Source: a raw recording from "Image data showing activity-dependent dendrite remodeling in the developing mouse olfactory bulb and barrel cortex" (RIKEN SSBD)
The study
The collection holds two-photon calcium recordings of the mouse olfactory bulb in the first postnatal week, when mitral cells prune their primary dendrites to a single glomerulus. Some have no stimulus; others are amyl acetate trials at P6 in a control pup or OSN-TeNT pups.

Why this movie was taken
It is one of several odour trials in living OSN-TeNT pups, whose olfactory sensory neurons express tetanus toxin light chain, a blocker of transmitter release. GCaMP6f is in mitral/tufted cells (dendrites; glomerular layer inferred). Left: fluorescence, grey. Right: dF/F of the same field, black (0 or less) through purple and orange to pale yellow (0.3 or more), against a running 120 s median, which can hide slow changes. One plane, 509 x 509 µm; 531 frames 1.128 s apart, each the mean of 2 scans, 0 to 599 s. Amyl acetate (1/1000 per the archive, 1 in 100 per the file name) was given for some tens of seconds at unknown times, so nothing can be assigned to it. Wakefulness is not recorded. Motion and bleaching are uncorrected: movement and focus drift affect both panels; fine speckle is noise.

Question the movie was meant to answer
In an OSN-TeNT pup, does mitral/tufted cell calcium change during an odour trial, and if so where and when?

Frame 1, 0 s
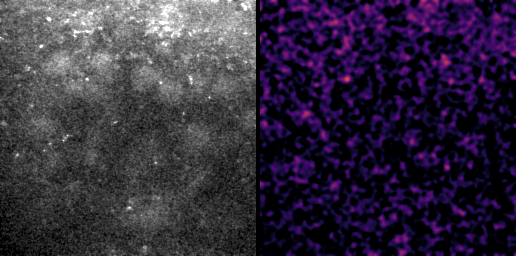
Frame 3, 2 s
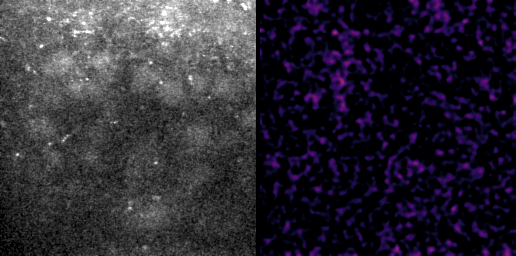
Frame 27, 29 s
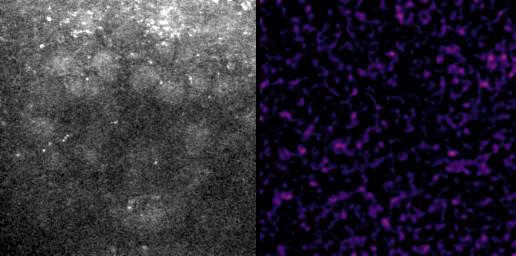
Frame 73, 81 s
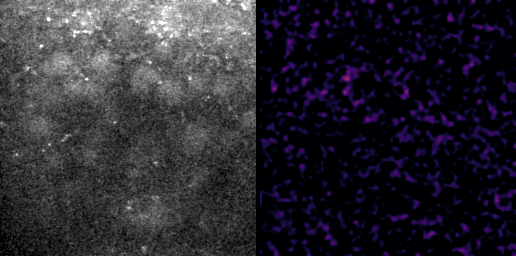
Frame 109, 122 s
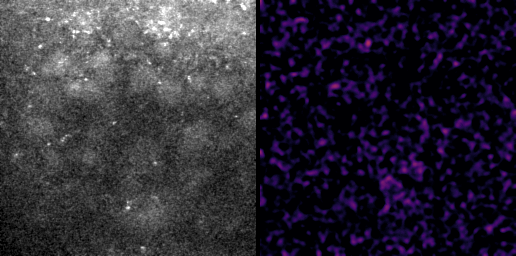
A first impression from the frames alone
One glomerular territory repeatedly switches between low and high calcium, holding each state for tens of seconds, although sensory release should be blocked. Seen: fluorescence is high at the start, falls about 15% near 30 s, is high again at about 57-75 s, from about 141 s to 200 s, and from about 250 s to 331-338 s, in the same outline and to similar levels. dF/F marks it at 158, 160, 307 and 324 s. Established: GCaMP6f decays within a few seconds after one burst, so plateaus this long need continued or repeated calcium entry. Other work finds a glomerulus-specific patchwork of spontaneous activity from about P3, produced inside the bulb [PMC11873734]. Inference: a self-sustained dendro-dendritic up-state in one glomerulus. The duration is unusual compared with single bursts. The tuft is cut by the frame, no calcium-independent marker exists and odour timing is unknown.

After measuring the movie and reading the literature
One bulb patch repeatedly stays bright for minutes
In one six-day-old mouse pup engineered so that its smell-sensing neurons should not release transmitter, a patch about the size of one glomerulus four times stayed roughly 8-16% brighter for about one to three minutes across two of three recordings, probably a slow form of already known activity, although neither its cause nor the block was tested.

What is not tested comes first. There is no calcium-independent colour, no focus reference, no odour timing, no drug, no control pup, and the block of sensory release is known only from genotype. What follows concerns one patch in one pup.

Newborn mitral and tufted cells are active before smell matters much; by P3 this activity is a patchwork of separate glomeruli made in the bulb (review PMC11873734).

The reported patch is real. At the right border a hazy area about 45 µm tall, cut by the frame, starts bright, falls at about 27 s, shows brief peaks near 48-70 s, and makes two plateaus, 148-201 s and 259-332 s. In Image0011 it makes two more, about 210-319 s and 357-544 s. At 9 of 9 transitions nothing elsewhere among 1,520 boxes steps more, although the times were picked from the patch. Three of five falls end within about 5 s; three of four rises are slow. Two fixed levels are not shown.

Drift is smooth, unregistered data show the same falls, and no repeated frames were found. Frame averaging cannot create levels this long. Against the calcium reading, texture beside the patch is slightly low at 332 s and a punctum in its margin dims by 10% and 4%, so a very local focus change remains possible. Image0008, same pup and patch, is negative although a 12% event would have been seen there at 4.4 SD. It therefore repeats in 1 of 2 testable movies.

Of 16 territories measured, three in Image0013 and two in Image0011 vary slowly by clearly more than the rest. One is an elongated region near the middle with its own plateaus, uncorrelated with the patch. Another, near x80,y85, rises with the patch near 150 s, so a shared trigger is not excluded.

Best explanation: sustained calcium entry into dendrites of one glomerular territory. Self-sustained dendro-dendritic excitation, intrinsic bistability, a few tonically firing cells and odour-linked activity are not told apart. The first reader's interpretation is partly supported.

The time scale is known: rat mitral cells fire bursts typically over 100 s, out of step with neighbours (PMC4254087), and accessory bulb glomeruli show infra-slow oscillations (PMC7244196). The likely source paper was not open. What is left as new is a glomerulus-sized calcium patch on this time scale in a P6 OSN-TeNT pup: a new case of a known kind. A recording centred on the tuft, with a red marker and logged odour times, would settle it.

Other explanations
1. Lateral drift at the frame edge: explains slow changes just above the patch (y 5-28), not falls within seconds while dx moves under 0.2 px. About 3%.
2. Local focus shift or tissue deformation: whole-field texture and most glomeruli do not step, but near-patch texture is slightly low at 332 s, a punctum in the margin dims, and there is no z reference. About 12%.
3. Vessel or haemodynamic shading: a darker zone lies at upper right but edge rows there do not step; falls within about 5 s do not suit slow tone change (inference). About 8%.
4. Other or unknown optical cause, about 7%.
The next two lie within the 70% for calcium:
5. Odour-linked activity (incomplete block or non-sensory drive): one or more plateaus could be odour-linked, since timing is unknown; a shared rise near 150 s in two territories would fit a common trigger. About 20%.
6. One or a few cells, or a non-mitral source through unspecific expression, rather than a whole glomerulus: frame cut and resolution cannot exclude it. About 20-25%.

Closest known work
Nearest in time scale, PMC4254087 (opened, passages): mitral cells of anaesthetized rats fire repeated bursts typically over 100 s with similar silences, asynchronous between adjacent cells; it discusses intrinsic bistability (Heyward et al. 2001) and dendritic glutamate as causes. Differs: rat, anaesthesia, sensory input intact, single-unit spikes.
Nearest in age and preparation, PMC11873734 (opened, parts): glomerulus-specific spontaneous activity made in the neonatal mouse bulb. Differs: no minute-long plateaus in the passages read.
PMC7244196 (opened, passages): infra-slow calcium oscillations (0.01-0.06 Hz), also at glomeruli, in the mouse accessory bulb; young adult slices.
PMC4684409 (abstract only): persistent firing in accessory bulb mitral cells through slow sodium removal.
PMC6762867 (Heyward et al. 2001): not available; known only as cited in PMC4254087.
Left as new: a glomerulus-sized calcium patch on this time scale in a P6 OSN-TeNT pup.

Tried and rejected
Lateral drift: rejected by registration and by unregistered data giving the same falls. Scanner-edge column artefact: rejected, only rows about 36-64 step. Global event: rejected, field medians near zero. Repeated or spliced frames: no frame pair in the main movie correlates above 0.46, and neighbours are no more alike than distant frames (lag-1 0.215, lag-5 0.209), so none found; the stated 266 distinct frames could not be recognised in the decoded video. If scans were paired, timing is good only to about 2-3 s. The two-scan averaging and light smoothing cannot make 50-190 s levels; the 120 s running median distorts the dF/F panel, but all measurements used the grey panel. Patch-second region anticorrelation: rejected, r -0.04 to -0.13. Image0008 as a repeat: a possible fall near 203 s was no stronger than elsewhere and the power test makes it negative for 12% events. The first raw step ranking was dominated by the dark corner and missed the patch; scaling by each box's noise at the patch's own transition times corrected this. First registration attempt failed on a software argument.

